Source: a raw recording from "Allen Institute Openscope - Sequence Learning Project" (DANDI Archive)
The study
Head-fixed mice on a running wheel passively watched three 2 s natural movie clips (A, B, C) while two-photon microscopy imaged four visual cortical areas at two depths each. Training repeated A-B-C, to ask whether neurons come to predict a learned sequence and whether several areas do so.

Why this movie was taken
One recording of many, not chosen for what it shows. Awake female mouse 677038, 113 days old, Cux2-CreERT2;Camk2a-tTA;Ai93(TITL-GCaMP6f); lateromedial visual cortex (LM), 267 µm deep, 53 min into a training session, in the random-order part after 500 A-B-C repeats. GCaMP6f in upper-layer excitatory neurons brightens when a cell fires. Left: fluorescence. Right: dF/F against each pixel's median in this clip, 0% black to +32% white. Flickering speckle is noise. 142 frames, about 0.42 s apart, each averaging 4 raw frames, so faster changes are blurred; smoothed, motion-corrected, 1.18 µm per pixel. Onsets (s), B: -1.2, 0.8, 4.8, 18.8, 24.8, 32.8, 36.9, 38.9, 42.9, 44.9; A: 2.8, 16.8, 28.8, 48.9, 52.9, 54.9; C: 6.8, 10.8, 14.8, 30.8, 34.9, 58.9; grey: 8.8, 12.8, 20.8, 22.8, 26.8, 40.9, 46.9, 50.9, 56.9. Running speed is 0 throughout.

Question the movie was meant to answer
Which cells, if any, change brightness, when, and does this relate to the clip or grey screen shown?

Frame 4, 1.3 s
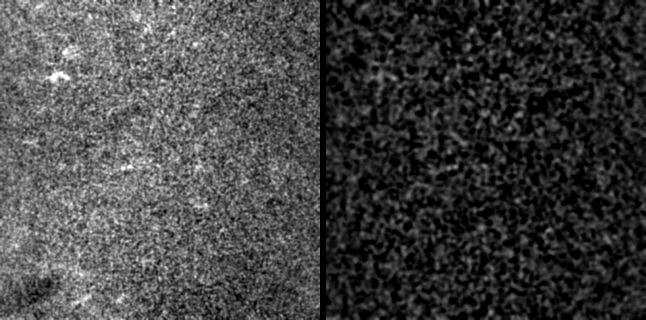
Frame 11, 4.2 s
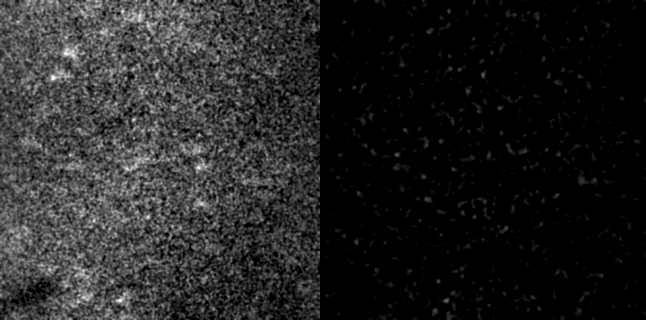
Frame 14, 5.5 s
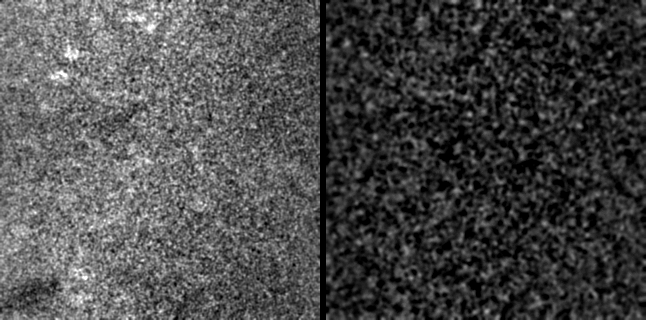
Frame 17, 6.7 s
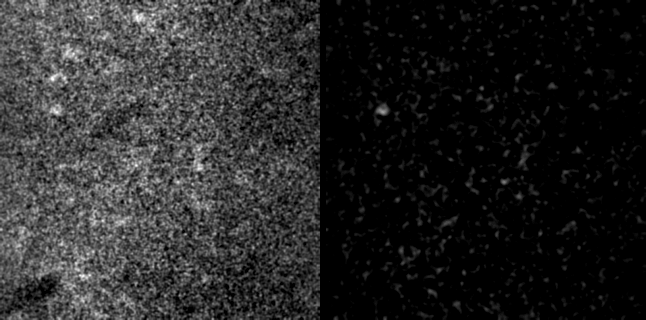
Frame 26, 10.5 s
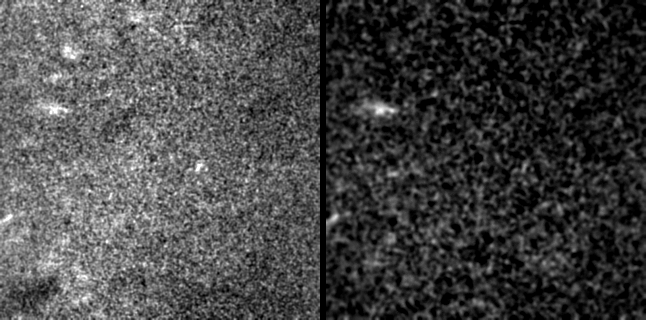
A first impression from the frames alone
The early-B neuron is silent only when B follows A, the trained order. Seen: clear rises 0.5-0.9 s into B at 33.6, 37.8, 39.5, 43.7 and 45.4-45.8 s. In those showings B followed C, C, B, grey and B. On the contact sheets the same site also shows weak, smeared brightening at 1.3-1.7 s (B after B) and a diffuse rise at 25.6 s (B after grey), again about 0.5-0.9 s into the clip. The two A-to-B showings (onsets 4.8 and 18.8 s) show nothing convincing there. Inference: the cell may be B-driven but suppressed when B is predicted by A, as expectation suppression or prediction error would give. A clip-specific after-effect of A would look the same. If the weak rises are real, both failures among nine testable Bs are the A-to-B ones, which chance alone gives in 1 of 36 arrangements. With only the five clear responses it is about 1 in 6. The idea is post hoc, there are only two A-to-B cases, and both fall early, so it is confounded with time.

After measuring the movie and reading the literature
Neuron misses some clip-B showings; order effect unproven
One visual-cortex neuron answered film clip B in seven of nine showings (five strongly, two weakly) and stayed silent in the two where B followed A, but both fell in the weak first half of a one-minute excerpt, so learned expectation is neither shown nor excluded.

A neuron in mouse area LM fires half a second to one second into film clip B. The first reader proposed that it is silenced when B follows A, the trained order. The test that would decide this, the full random block matched for time and pupil, cannot be run here: there are two A-to-B showings in the excerpt and none in the earlier recording of the same cell.

The silence is real. Clip-locked brightness, most simply screen light, also appears in a blood vessel, so the cell was compared with its surroundings. It exceeds every one of 20 non-B showings in seven of seven Bs not preceded by A (five strong, two weak and diffuse) and in neither of two A-to-B showings. Position, focus and stimulus light were normal.

The cause is open. Both A-to-B showings are early, and all four early Bs are weaker than all five late ones. A step in time fits better than context and survives a search over cut points (p 0.017), although a linear drift fits worse than context, and the seven other Bs show no significant trend (p 0.43). Within the early half the order pattern is a 1 in 6 event.

Three weeks earlier, with no training on record, the same field shows the same cell answering probably the same clip at the same moment. It clearly misses one of eight Bs (after B) and nearly misses another (after C), with no A before either. So lapses do not need A or training. They are rarer than after A: pooled, two of 15 against two of two (p 0.044), which counts against my reading. The clear lapse could be adaptation. The cell also fired in one A showing that day.

Other cells do not settle it. Of 24 B-responsive sites in three movies, 14 are lower after A, two are below all other showings (both PM, about chance), and misses are 8 of 68 after A against 9 of 109 otherwise. Pooled responses are higher after A in LM of another mouse, slightly lower in V1 and PM.

Episodes fixed in time but variable in gain are described for V1 natural-clip responses (PMC8397750). Enhanced responses to unexpected gratings are known (PMC9981605), while sequence training gave no significant substitution response (PMC10849505). What remains new is one LM example.

My ranking is inference: ordinary variability with slow gain about 72%, after-effect of A 12%, learned expectation 10%, artefact or eye movement the rest. Averaging cannot hide a strong response; the one-minute excerpt can create the apparent rule.

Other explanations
1) Adaptation or another after-effect of clip A, with or without training: about 12%. For: 2 of 2 silent after A. Against: both early. Untested on day 92 (0 A->B).
2) Suppression of B because training made A predict it: about 10%. Same pixels, plus a need for a training effect, which is untested: no A->B before training. Other cells: pooled held-out response after A v other LM mouse 684475 4.97 (n4) v 4.06 (n5), opposite; V1 day 102, same mouse, 1.56 (n3) v 1.72 (n6) and PM 5.65 (n2) v 6.51 (n4), both slightly in the predicted direction. Sites with lower mean after A: 14 of 24; misses 8 of 68 after A, 9 of 109 otherwise. No clear effect, but different cells and areas, so this does not rule it out for this cell.
3) Artefact (movement, focus, screen light, neighbour) for the silence: about 3%; see checks. The two weak rises may include the neighbour at x 146, y 158; if false, the early half is silent in 4 of 4 and the order pattern disappears.
4) Other causes, such as eye position or blinks: about 3%, untestable.

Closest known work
Nearest: PMC8397750 (opened passages): V1 excitatory cells answer repeated natural clips in short episodes, stable in time, unstable in gain across weeks, with high trial variability. Same: fixed moment in the clip, variable gain, seen weeks apart. Differs: V1, not LM; no sequence training. Left as new: only one LM example, after training.
PMC10849505 (opened passages): ABCD training in V1 L2/3; more activity to an omitted item, no significant response to substitution. Differs: V1, 250 ms images.
PMC9981605 (opened passages): larger V1 gain for unexpected gratings, the direction the reader proposed. Differs: gratings at 4 Hz.
PMC12803279 (opened passages): context and strong stimulus-specific adaptation in V1. Differs: five-item sequences.
PMC12614811 (abstract only): cortical state and response variability in cat areas 17/18.

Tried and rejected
Raw brightness or dF/F as a readout: swings with the clip in a vessel too.
Other B-locked cells in the main movie as internal controls: no other strong one.
Neighbour at x 146, y 158 as source: not B-locked on either day.
Linear drift instead of a step: worse than context (residual 24778 v about 18000); a step after 3 showings (17380) about equals context and only the step after 4 (11006) clearly beats it.
B-only specificity: on day 92 the cell also fires in one A at 12.8 s (5.6 sd) and non-B peaks reach 304, so it is not purely B-driven there.
C after B and A after C: no consistent suppression; A after C is lower in three of five movies (main, V1, PM) with 1-2 cases each, not pursued.
One V1 site (day 102, y 105, x 19) misses B after grey and C, is low after C and A, and answers after A at 38.8 s (10.1) and 54.8 s (6.9).

